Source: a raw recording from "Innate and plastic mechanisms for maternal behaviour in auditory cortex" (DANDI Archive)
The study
Mouse pups away from the nest emit ultrasonic distress calls, and virgin females can learn to retrieve them while co-housed with a mother and litter. The authors imaged calcium in excitatory or inhibitory neurons of the auditory cortex of female mice while playing pure tones, pup calls, or calls morphed to be faster or slower.

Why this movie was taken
It is one of many recordings made to compare cortical responses across stages of pup experience (naive, first retrieval, 24 h later). Mouse NV21 (C57BL/6), a virgin female tested for retrieval every 12 h, was imaged in vivo when she had just begun to retrieve. Calls with changed intervals between syllables were played; sound times are not stored. Single grey panel: two-photon imaging of a calcium indicator (type not recorded) in excitatory neurons; a cell brightens as calcium rises with firing. Raw frames 465-698 of 1220, about 3.9 frames per second, 59.14 s; clip time starts at 0 s, not at the start of the recording. Running mean of 3 frames (0.8 s), light smoothing, fixed contrast, gamma 0.7, enlarged 1.5-fold. No motion or bleaching correction; scale not recorded; the picture may be rotated or mirrored. The clip was not chosen for its content and may be uneventful.

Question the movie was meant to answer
Which excitatory neurons, if any, change in brightness during playback of tempo-morphed pup calls, when, and how strongly?

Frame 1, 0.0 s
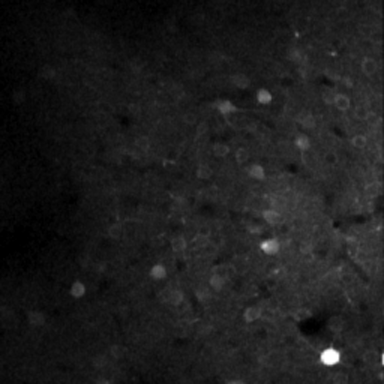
Excitatory neurons of a virgin female's auditory cortex make up this scene, probably pyramidal cells of the upper layers. They receive sound-driven input from thalamus and neighbouring cortex, and local inhibition normally limits their firing to brief, sparse responses. When a cell spikes, calcium enters through voltage-gated channels and the indicator brightens, then fades over a second or so as calcium is cleared; at 3.9 frames per second, bursts should be visible but single spikes may not be. Pup calls come in rhythmic bouts, so changing the intervals between syllables asks whether these cells are tuned to the natural tempo, and whether that tuning is broad or narrow as she begins to retrieve.

At this moment most somata are dim, many of them rings because the indicator stays out of the nucleus, which suggests low resting calcium. A few are filled and brighter, and one near the large dark vessel is saturated, so further rises there would be hidden. Filled nuclei more often reflect heavy indicator expression than firing, and a single frame cannot separate the two. Fine processes and hazy neuropil lie between the cells, and dark gaps are probably blood vessels. Labelling or optical access is poorer on the dim side, so silence there means little.

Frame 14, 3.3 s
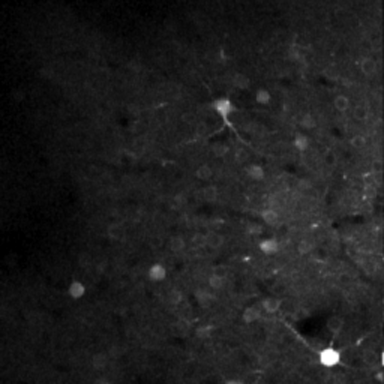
Several neurons fire here at different times, so this does not look like one shared population response. The bright central cell roughly doubles by 0.8 s, then loses half of that rise within about a second. That fast rise and slower fall fits a short burst followed by calcium clearance, so its brightness is not just heavy expression.

The neuron with branching dendrites follows, rising from about 1 s to roughly two and a half times its starting brightness by 3.1 s as its dendrites light up along their length. Spikes travelling back into the dendrites could fill both soma and branches with calcium. The far lower-left soma about doubles by 2.6 s, and near 3.3 s the saturated cell's dendrites and a ring-shaped soma beside the large vessel brighten too. Because that saturated soma is already at the display ceiling, its dendrites are the only place its firing can show. A change of depth is a poor explanation: the vessels keep their form, and the tissue only creeps sideways by a fraction of a soma's width. Meanwhile the round soma beside the branching neuron fades from a bright start, perhaps after firing before the clip begins. Without sound times, none of this can be tied to a call.

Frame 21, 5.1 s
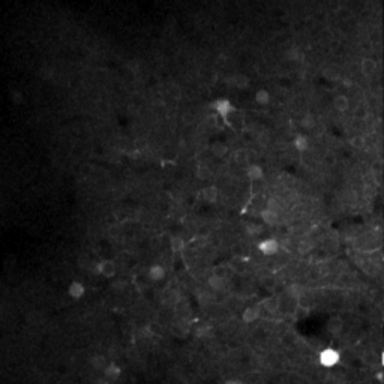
Several neurons brighten almost together here, probably a brief shared burst of firing, while the cells that fired a second or two earlier are clearing calcium. Between about 4.4 and 5.1 s a beaded process below one mid-field soma nearly doubles, a dim neuron with fine processes emerges, a small cell beside the far lower-left soma rises almost threefold, and the bright central cell rises about 1.6-fold from its trough. Rising calcium can reveal thin processes and cells that were too dim to see at rest.

Over the same second the branching neuron loses its long lower dendrites and the saturated cell loses its own. Both had peaked before 3.5 s, so their fading fits clearance, with thin dendrites dimming before the soma. This mixture of gains and losses could suggest a shift in depth, but the vessels keep their form and place, and each structure that fades is one that had recently flashed.

A call could drive such a shared event, and so could spontaneous cortical activity; without sound times the two cannot be separated.

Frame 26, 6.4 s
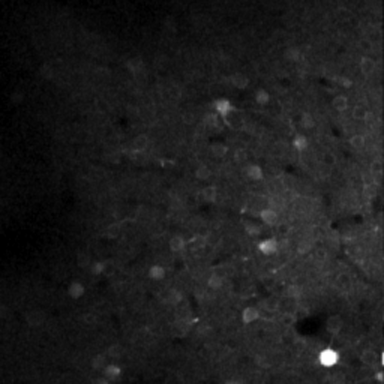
The neurons that brightened together near 5 s are now clearing calcium. The beaded process below the mid-field soma fades from about 5.6 s and is mostly gone by 6.4 s, the thin neuron's descending process fades, and the small cell beside the far lower-left soma loses about half of its rise in a second. The vessels keep their form throughout, so this looks like decay of a brief shared event rather than cells leaving the optical section. The branching neuron and the far lower-left soma also keep dimming from their earlier peaks.

The soma beside the large vessel brightens modestly, by about a fifth, peaking near 6.3 s. That could be a little firing, but the change is small enough to leave uncertain.

The bright central cell eases from its second rise near 5 s without returning to its low. Repeated firing, with calcium not fully cleared between bursts, would produce that. Nothing here can be linked to a call.

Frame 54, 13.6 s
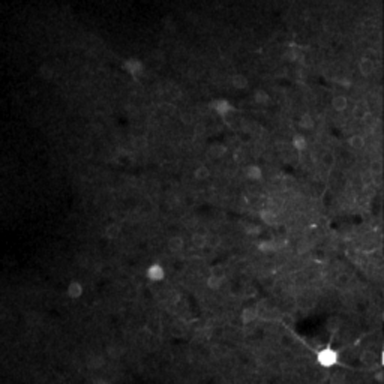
The bright central neuron fires at least two bursts in quick succession here. It peaks near 7.2 s and again near 8.2 s, at about two and a half times its preceding low, then loses half of that rise in about 1.5 s and keeps fading to 13.6 s. Beads beside it brighten and fade with it, perhaps calcium in one of its own processes. A ring-shaped soma higher in the field doubles by 8.7 s and loses half its rise within a second, a briefer burst. Fine processes toward the vessel flash then too, but their parent cell is unknown.

A second group becomes active late in the interval. The saturated cell's dendrites light up progressively to about 13.1 s, and the round neuron at lower left rises more than threefold from 11.0 to 13.3 s as thin dendrites appear from its soma. A soma with a process on the dim side peaks at the same moment, and by 13.6 s the far lower-left soma is beginning to rise. The vessels stay sharp and in place, so these cells probably fire together rather than drift into focus. Activity therefore ranges from single cells to a shared event; neither can be assigned to a call.

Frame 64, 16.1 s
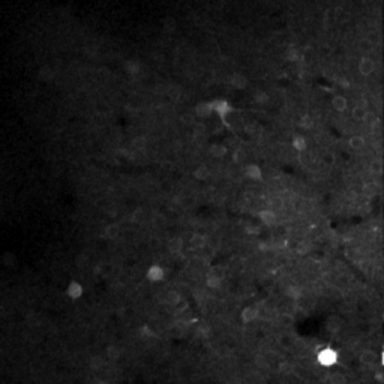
A shared wave of firing runs through many neurons here, then clears. Just after the round neuron's peak, the far lower-left soma rises about sixfold from its level near 13 s, turning from a ring to filled by about 14.8 s, and the branching neuron gains about 1.6-fold as its descending dendrite lights up. A dim soma beside it roughly triples, a triangular cell near the lower edge of the field does the same by 14.3 s, and a crescent-shaped structure hugging the saturated soma brightens. Surrounding neuropil rises a little too, as expected if many axons and dendrites take part. Vessels and ring-shaped somata keep their form, and during the rise gains far outnumber losses, so a shift in depth does not explain it.

The round neuron halves its rise within about two seconds and the saturated cell's dendrites fade to near nothing by 16.1 s, both consistent with calcium clearance. A bead in the brighter neuropil peaks around 14.1–14.3 s without a matching rise in the adjacent soma; it could belong to a separate axon or dendrite. Another soma with a process brightens beside the vessel near 15.4 s.

A coordinated event like this could be a response to a sound, but the same neurons could also have been recruited spontaneously.

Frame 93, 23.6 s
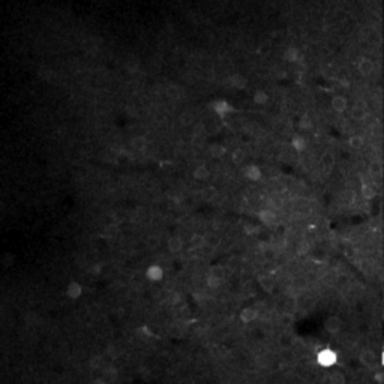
A small group of neurons fires near 18 s, followed by scattered weaker events. By about 18.4 s a small cell near the far lower-left soma rises more than threefold, another small cell beside a process on the dim side does the same, and a ring-shaped neuron near the better-labelled edge brightens together with its process. All lose half of their rise within about a second, and more places brighten at that moment than independent timing should give. The saturated cell's dendrites follow, strongest near 19 s and mostly gone by 22.3 s, which suggests another burst in a soma too bright to show it.

The soma beside the branching neuron rises about 1.6-fold by 21 s and eases. The round lower-left neuron declines unevenly to about 21.5 s, then rises 1.7-fold by 22.5 s, while the ring-shaped neuron near the edge brightens a second time. The far lower-left soma and the branching neuron mostly fade, with a partial recovery of the former near 20 s; their dimming fits clearance after the earlier event.

The vessels hold still, so wandering focus is not needed to explain this. The central neuron does not repeat its bursts. The 18 s event is a candidate for a shared response, though nothing times it to a call.

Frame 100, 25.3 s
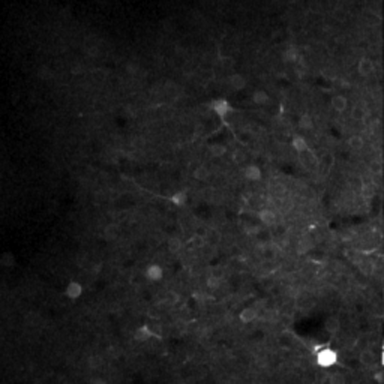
Many neurons probably fire together here, the clearest shared event yet, and calcium fills their dendrites within about a second. From 24.6 s a mid-field neuron rises to three times its resting level by 25.3 s, showing its soma and a long, thin process. The triangular cell near the lower edge and the crescent-shaped structure beside the saturated soma both more than double, and the branching neuron gains about 40% as two descending dendrites light up. The far lower-left soma nearly doubles, and the saturated cell's own dendrites brighten more modestly.

A quick change of depth could bring dendrites into view, but it should also remove other structures. Almost nothing dims here: ring-shaped somata hold or rise slightly, and the vessels stay in place. About a third of the active sites tested rise within the same second, well above what independent timing would give.

The central and round lower-left neurons stay quiet, so this is a subset of the network rather than a wave through every cell. A call could recruit such a set, but spontaneous population bursts also occur in layer 2/3 of auditory cortex in awake mice (PMC12866753). Without sound times the two cannot be told apart.

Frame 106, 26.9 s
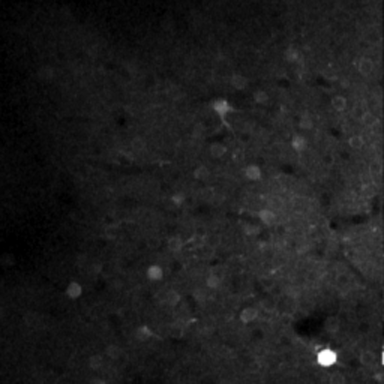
The neurons that fired together near 25 s are now clearing calcium. The mid-field neuron peaks by 25.6 s and loses half of its rise in about a second; its long process is gone by about 26.1–26.4 s, before its soma. The branching neuron shrinks back to one short dendrite while its soma dims only slightly, and the triangular cell and the crescent-shaped structure beside the saturated soma fade over the same period. Thin processes going first is what faster calcium clearance in small volumes would produce.

The fading is nearly one-directional: losses are widespread, while virtually no structure gains brightness. Faint somata, including those below the branching neuron, look clearer mainly because the glow around them recedes. A return from a change in depth should instead bring new structures in as others leave.

The central neuron holds steady and the round lower-left neuron eases a little, as before the event. A sharp common rise followed by decay fits shared firing better than movement. Whether a call or the network's own activity started it remains open.

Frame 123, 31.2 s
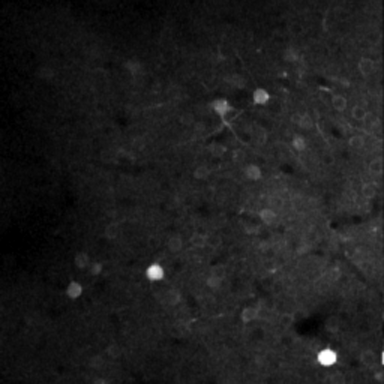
The round lower-left neuron almost certainly fires a strong burst, the strongest single-cell activity so far. It is modest through 28.4 s, then bright by 29.2 s as several thin dendrites light up along their length from its soma, and it reaches about four times its starting level by 30.7 s, while neighbouring rings and the large vessel keep their form. Calcium entry driven by spikes spreading back into the dendrites would explain this. The branches are clearest near 29.7 s and mostly gone by 31.2 s, while the soma stays bright, as expected if thin processes clear calcium faster.

Other neurons follow in turn. The beaded mid-field process and a dim-side soma with a process brighten near 30 s, two small cells emerge beside the far lower-left soma, and that soma nearly triples by 30.5 s. By 31.2 s the soma beside the branching neuron has risen several-fold and the branching neuron is brightening with its dendrites; one of the newly visible processes crossing them may belong to that neighbouring soma.

The onsets spread over about two seconds, so firing here looks more like a sequence than one synchronous event. It cannot be tied to calls.

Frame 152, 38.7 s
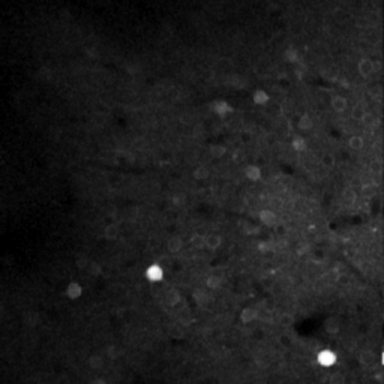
The round lower-left neuron finishes one burst and then fires twice more. Its soma dims to about 35 s, consistent with calcium clearance, then more than doubles by 36.1 s with thin processes extending from it, one running far toward the large vessel. They are gone by 37.4 s as the soma dims. A further burst by 38.4 s takes the soma at least as high as before, with much fainter processes. Dendrites that light up and fade with successive bursts support the reading of dendritic calcium driven by spikes.

The far lower-left soma is near its low at 36.1 s, so it does not join the first of these bursts, but it triples by 38.4 s together with the second. The branching neuron and the soma beside it peak near 31.5–32.3 s, then lose their processes and dim over the next few seconds, as calcium clearance would produce.

A triangular cell near the lower edge brightens only near 32.5 s, and branched processes toward the better-labelled edge light up from about 32.8 s and are fullest near 34–35 s, while the vessels beside them stay clear; both are probably brief firing. The tissue jitters slightly at 33–35 s, and ring-shaped somata sharpen afterwards. Activity is mostly staggered, with no field-wide event.

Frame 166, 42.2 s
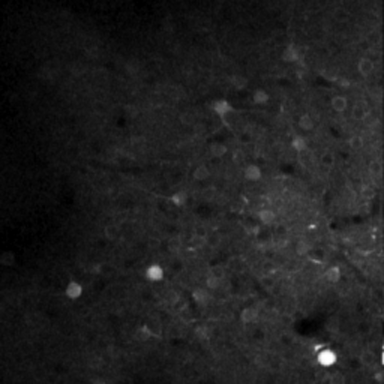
A set of neurons that fired together near 25 s is recruited again, probably as another shared burst. From about 41.2 s the crescent-shaped structure beside the saturated soma and the far lower-left soma rise, the latter more than threefold by 42.2 s; the mid-field neuron shows its long process again and reaches two and a half times its resting level, and the triangular cell near the lower edge and the branching neuron with its dendrites follow. Ring-shaped mid-field somata lose contrast against brighter surrounding neuropil but do not themselves dim, and the vessels stay in place, so a shift in depth is a poor explanation. The saturated cell's own dendrites stay dark this time.

Just before, near 40.4 s, a ring-shaped soma at the better-labelled edge nearly doubles with a process below it and loses half of that rise within a second. The beaded mid-field process and the small cell beside the far lower-left soma flash at the same moment, as they did near 5 and 30 s, which suggests a second recurring group. The round lower-left neuron dims gradually from its last burst, consistent with clearance.

Recurring sets could reflect repeated calls or recurring spontaneous ensembles; sound times would be needed to decide.

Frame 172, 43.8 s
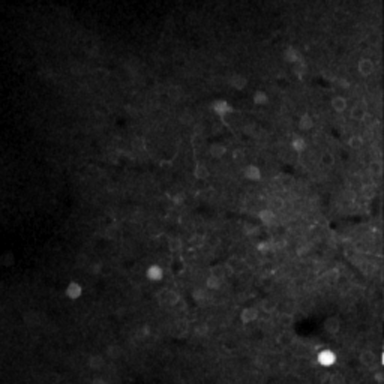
The neurons that fired near 42 s are now clearing calcium, and losses spread across the field while very little gains. From about 43.0 s the mid-field neuron loses its long process and dims, and the triangular cell, the crescent-shaped structure beside the saturated soma, the soma beside the large vessel and bright beads in the nearby neuropil all fade. The far lower-left soma and the branching neuron decline more slowly, and the branching neuron keeps its main dendrite.

A few thin structures do appear. By 43.3–43.5 s a long, thin process brightens above a ring-shaped mid-field soma and a curled process appears nearby. That soma itself barely changes, so the process may be an axon or dendrite of another cell passing it, filling briefly with calcium. Since the vessels hold still, this need not mean a new depth.

A small spot in the bright neuropil brightens from 43.0 s and eases slightly by 43.8 s, and could be local activity. The round lower-left neuron keeps fading. The saturated soma begins to fall below the display ceiling, so its calcium is probably dropping too. No new shared event is visible.

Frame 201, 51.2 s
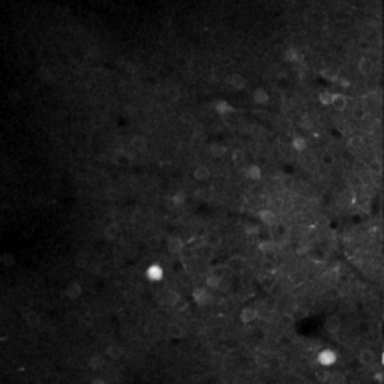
Two bouts of firing occur here, a small group near 45 s and then the round lower-left neuron. A filled soma between that neuron and the large vessel brightens with short processes from about 44.5 s; by 45.6 s a ring-shaped soma beside the vessel more than doubles, and the branching neuron gains about 30–40% with its dendrite. The far lower-left soma rises slightly with them, then fades to about a third by 50 s. These changes rise faster than they fall while the vessels stay put, so they are probably firing and clearance.

The round neuron dims to about 46 s, then is bright by 47.6 s with thin dendrites extending sideways and down toward the large vessel. Its soma reaches about three times its low by 48.6 s and stays high as those dendrites fade, then eases by 51.2 s. Dendrites fading before the soma repeats the 29–31 s sequence and again fits faster calcium clearance in thin processes.

The saturated soma falls steadily below the display ceiling, which suggests it has stopped firing. From about 50.5 s a small soma near the better-labelled edge brightens beside a ring-shaped neighbour and a long, thin process, reaching more than twice its resting level by 51.2 s, a new burst. None of this involves the whole field.

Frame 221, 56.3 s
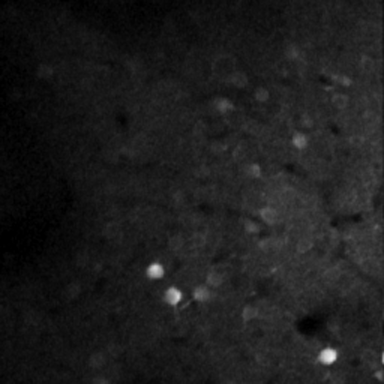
A previously quiet neuron just below the round lower-left neuron almost certainly fires a strong burst, and several others fire with it. It is barely visible at 53.0 s, a bright ring with short processes by 53.8 s, and filled and brightest at 54.5 s, more than eight times its resting level; it then dims slowly to 56.3 s while its dendrites fade. The ring fits calcium rising in cytoplasm around a nucleus with little indicator; it may fill as glow from above and below the nucleus adds in. Neighbouring somata keep their form through the rise, so depth change is a poor explanation.

The round neuron dims to 53.2 s, then rises about 1.6-fold by 54.5 s, a further burst. A branch point and beaded processes in the brighter neuropil flash with them and are mostly gone by 55.6 s. More sites brighten at once than independent timing would give, so shared input is likely, from a call or from the network itself. About a second earlier, the saturated soma, now well below the display ceiling, rises about 1.6-fold from 52.5 to 53.5 s, showing the kind of burst hidden while it was saturated.

The small soma near the better-labelled edge holds its rise to about 52.7 s, then fades over a second or so, completing its own burst. By 56.3 s many ring-shaped somata blur and the tissue shifts slightly, a real movement.

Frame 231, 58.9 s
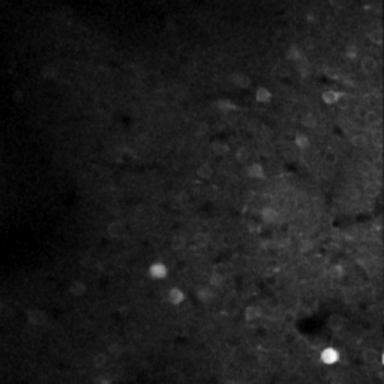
The recently active lower neuron is probably clearing calcium after its burst. It dims by about half from 56.3 to 58.9 s and loses its short processes by about 57.1–57.6 s, again before its soma. It is still visible more than 4 s after its peak, like the central neuron's earlier fade, so either clearance is slow or some firing continues. The soma beside it fades too, and the round neuron above dims slightly.

The tissue really moves here, unlike during the earlier bursts: vessels and somata shift together by about a quarter of a soma's width, blur and then sharpen again, so small changes in this interval are unreliable. The movement probably adds to some of the dimming, and a triangular mid-field soma becomes clearer as others fade.

Within the last half second, a ring-shaped soma near the better-labelled edge brightens more than twofold with a short process, apparently the same neuron that fired near 51–53 s, and the round soma beside the branching neuron roughly doubles. The shift has nearly settled by then, so firing is likely for the first, but the clip ends before any decay can be followed.

Across the minute, neurons fire both alone and in shared bursts. Without sound times, neither can show tuning to call tempo.

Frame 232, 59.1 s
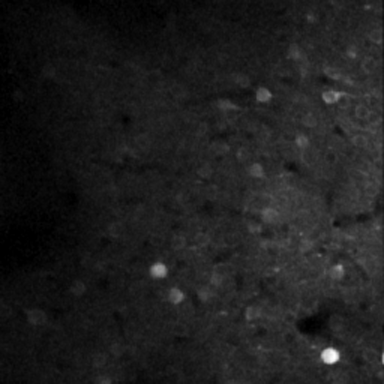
Two neurons keep brightening in this last quarter second, probably starting to fire. The ring-shaped neuron near the better-labelled edge gains about another fifth and its process becomes easier to follow, while the round soma beside the branching neuron gains about 40%. The tissue hardly moves in this step, so settling focus alone would not readily explain rises this large. The running mean spreads any sudden onset over neighbouring frames, so the true rise may be sharper.

Some of what changes nearby may still be optical. Several ring-shaped somata near that edge sharpen together, the soma above the large vessel becomes more distinct, and a small bead beside the brighter neuropil fades. These small, mixed changes fit a section still settling after the movement, though a shared rise across that corner of the field is also possible.

The round lower-left neuron dims slightly and the one below it is essentially unchanged; this step is too short to show much further calcium clearance. With no decay to follow and no sound times, the new rises remain probable rather than proven.

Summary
Auditory cortical excitatory neurons combine sound-driven and local input, and inhibition usually keeps their firing sparse. Spikes admit calcium, which brightens the indicator and then clears. In this minute most somata stay dim while a minority fire, some alone and some together. The central neuron peaks near 0.8 s and at 7.2–8.2 s, then stays low. The round lower-left neuron fires near 13, 29–31, 36, 38 and 48 s, and again at 54.5 s as the quiet neuron below it bursts. Shared bursts light many somata and dendrites near 5, 13–14, 18, 25, 42 and 54 s.

Vessels drift slowly sideways at first and are then nearly still until about 55.5 s, so these bursts are firing rather than changes of depth. From 55.5 s the tissue does move, and by 59.1 s it has probably returned near its starting plane, since a faint far-lower-left cell seen at 0 s reappears. The neuron near the better-labelled edge is then more than twice as bright as at 0 s, so late firing is likely. The round soma beside the branching neuron was equally bright at 0 s, so for it a change of plane remains possible.

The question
The movie answers this partly. It shows which neurons brighten, when and roughly how strongly, but not whether calls drive them. From display brightness, relative to each cell's preceding low, the neuron below the round one rises more than eightfold (54.5 s), the far lower-left soma about sixfold (14.8 s), the round neuron about three- to fourfold (13.3, 30.7 and 48.6 s), the soma beside the branching neuron more than fourfold (31.5 s), the mid-field neuron threefold (25.6 s), and the central neuron two- to two-and-a-half-fold. One neuron is saturated for the first 40 s or so, hiding its soma's responses. The shared events near 18, 25, 42 and 54 s involve more sites than independent timing would give, most clearly at 25 s and only narrowly at 42 and 54 s. They are candidate call responses, but spontaneous population bursts also occur in awake auditory cortex (PMC12866753). Without sound times, neither call responses nor tempo tuning can be judged.

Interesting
1. Dendrites light up with the soma and fade before it (29–31, 47–51 and 53–57 s). Spikes spreading back into thin processes that clear calcium quickly would explain this; calcium signals were also slower in soma than dendrites in layer 5 neurons of visual cortex (PMC6974354). Confidence is high for firing, moderate for the mechanism. Faster imaging of soma and dendrites would test it.

2. The round neuron bursts repeatedly, while its neighbour fires strongly once, late. This could mean call responses differing between cells, spontaneous bursting, or brain-state changes. Confidence in the difference is high; the cause is unknown. Repeated trials aligned to sound onset, with silent trials and pupil tracking, would separate these.

3. The same cells fire together near 25 and 42 s, including the mid-field neuron, a triangular cell, the branching neuron and the far lower-left soma. A recurring ensemble is likelier than movement, because vessels hold still, few structures fade as the cells rise, and the whole set then decays. Shared bursts also appear in two other recordings of this field. Confidence in shared firing is fairly high; whether calls trigger it is unknown. Sound times, silent blocks and movement tracking would test it.

